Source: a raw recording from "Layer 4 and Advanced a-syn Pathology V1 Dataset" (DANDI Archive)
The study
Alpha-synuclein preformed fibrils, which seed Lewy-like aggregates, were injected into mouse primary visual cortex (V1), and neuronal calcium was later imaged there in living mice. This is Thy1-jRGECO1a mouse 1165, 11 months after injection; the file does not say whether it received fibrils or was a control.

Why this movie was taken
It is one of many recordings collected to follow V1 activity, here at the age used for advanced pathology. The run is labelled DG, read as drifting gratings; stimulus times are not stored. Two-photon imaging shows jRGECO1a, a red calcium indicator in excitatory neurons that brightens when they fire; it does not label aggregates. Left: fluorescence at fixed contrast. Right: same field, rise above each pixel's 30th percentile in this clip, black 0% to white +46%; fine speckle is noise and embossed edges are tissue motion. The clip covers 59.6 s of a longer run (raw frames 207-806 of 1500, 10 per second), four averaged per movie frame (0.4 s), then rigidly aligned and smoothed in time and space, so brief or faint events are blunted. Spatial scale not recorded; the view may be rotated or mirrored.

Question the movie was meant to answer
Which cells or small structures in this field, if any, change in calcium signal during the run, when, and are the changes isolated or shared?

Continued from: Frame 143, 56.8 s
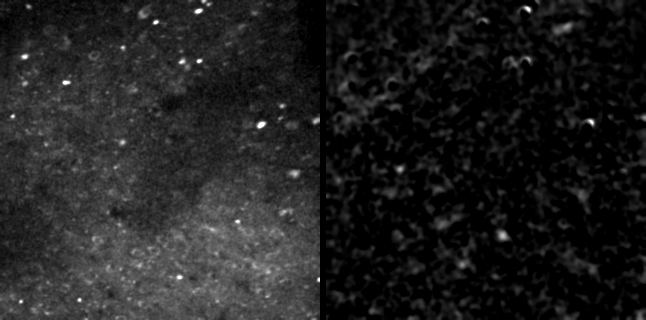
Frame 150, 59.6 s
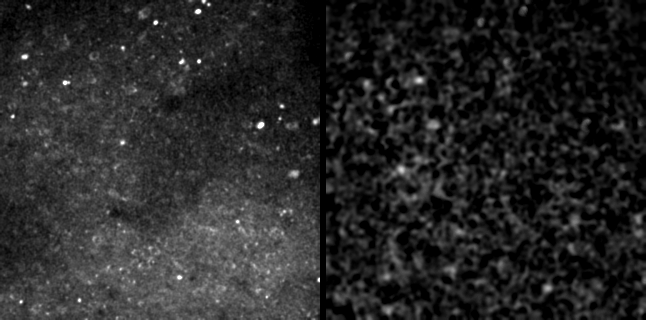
Two small sites in the dim mid-field tissue hold calcium far longer than most structures in this clip, while neuropil stays low. One has been raised, with dips, since about 54.8 s, peaks again near 57.6 s and is still up at 59.6 s. The other, which fired at 50.0 s, is clear from 57.6 s to the end. Neither matches a very bright punctum, so repeated spikes are plausible; focal drift is possible, but the indicator clears too fast for one burst to last this long.

The well-lit site that had just fired dims by 57.2 s and is gone by 57.6 s, as expected of clearance. A ring-shaped soma near the edge is modestly raised from 57.6 to 58.8 s, then fades.

The crescents at puncta largely disappear by 57.6 s, so tissue had moved back, yet neuropil remained low until 59.2 s; motion alone does not set it. At 59.6 s the raw fluorescence of the whole field is about 5% higher while puncta keep their brightness, so a new shared rise is beginning, close to 4 s after the last.

Overall, this clip shows mostly brief local transients, some of them recurring together, over a shared background. The soma beside the brightest punctum has brightened about every 4 s throughout, a regularity that suggests timed drive such as a repeating stimulus.

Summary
Excitatory neurons in this V1 field fire in short bouts, and part of the activity keeps a 4 s beat. Spikes admit calcium, jRGECO1a brightens, and the signal fades as calcium is cleared. Several bouts belong to the same cells. A soma at the field's edge fired at 2.0, 7.2, 10.0, 38.8, 47.2, 50.4 and 54.8 s; a low neuron at 17.2-19.6 and 45.2-47.2 s; the soma beside paired puncta at 8.4, 20.4, 40.4 and 52.4 s. The neuron beside the vessel shadow peaked at 5.2 s, during the largest tissue displacement. Most bouts lasted about a second, some about two. Neuropil, the packed dendrites and axons, rose most at 4.0-5.6 s, and also near 8, 20, 24, 36, 39.6, 48, 54 and 56 s; it was lowest near 6.8, 22.4, 25.2, 29, 37.2 and 49.2 s. Motion contributes to some swings, clearly at 5 s, but several occur with steady puncta. The soma beside the brightest punctum brightened in all fifteen 4 s cycles while neighbouring puncta did not follow.

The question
Largely answered. Somata and smaller structures clearly change, and the changes are both isolated and shared. The best isolated cases are the edge soma (9.6-10.8 s) and the low neuron (18.8-19.6 s, 45.2 s), which brighten in raw fluorescence without a matching change in puncta. Sharing takes three forms: neighbouring sites coincide (40.0, 47.2, 52.0 s), neuropil swings across the field, and scattered sites plus neuropil repeat every 4 s. The same beat stands out in another grating-labelled run of this mouse but not in its spontaneous run, so a 4 s stimulus cycle is the likely driver. Without stimulus times, a named treatment or aggregate labelling, no event can be tied to a particular grating or to pathology.

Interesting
1. The soma beside the brightest punctum, one site in the ring-shaped cluster and several others rise every 4 s, as does the neuropil. A repeating stimulus that these cells answer on every trial would explain it. The beat is sure, its link with gratings probable. Aligning per-cell traces to stimulus logs would test it and show tuning.

2. The ring-shaped cluster lights up often, but different cells take part: one at 17.2 and 19.2 s, another at 9.2, 18.4 and 29.6 s, and a third on the 4 s beat (40.4, 44.4, 52.4 s). Neighbours with different tuning or drive would do this. I am fairly sure the cells differ; why is a guess. Per-cell tuning curves with neuropil subtraction would test it.

3. The largest neuropil rise, the most active somata and the largest tissue displacement coincide at 4.8-6.0 s. A moving, aroused animal could cause all three, or the new plane could reveal other cells. I am unsure. Running and pupil records, with a calcium-insensitive reference fluorophore or volumetric imaging, would separate them.

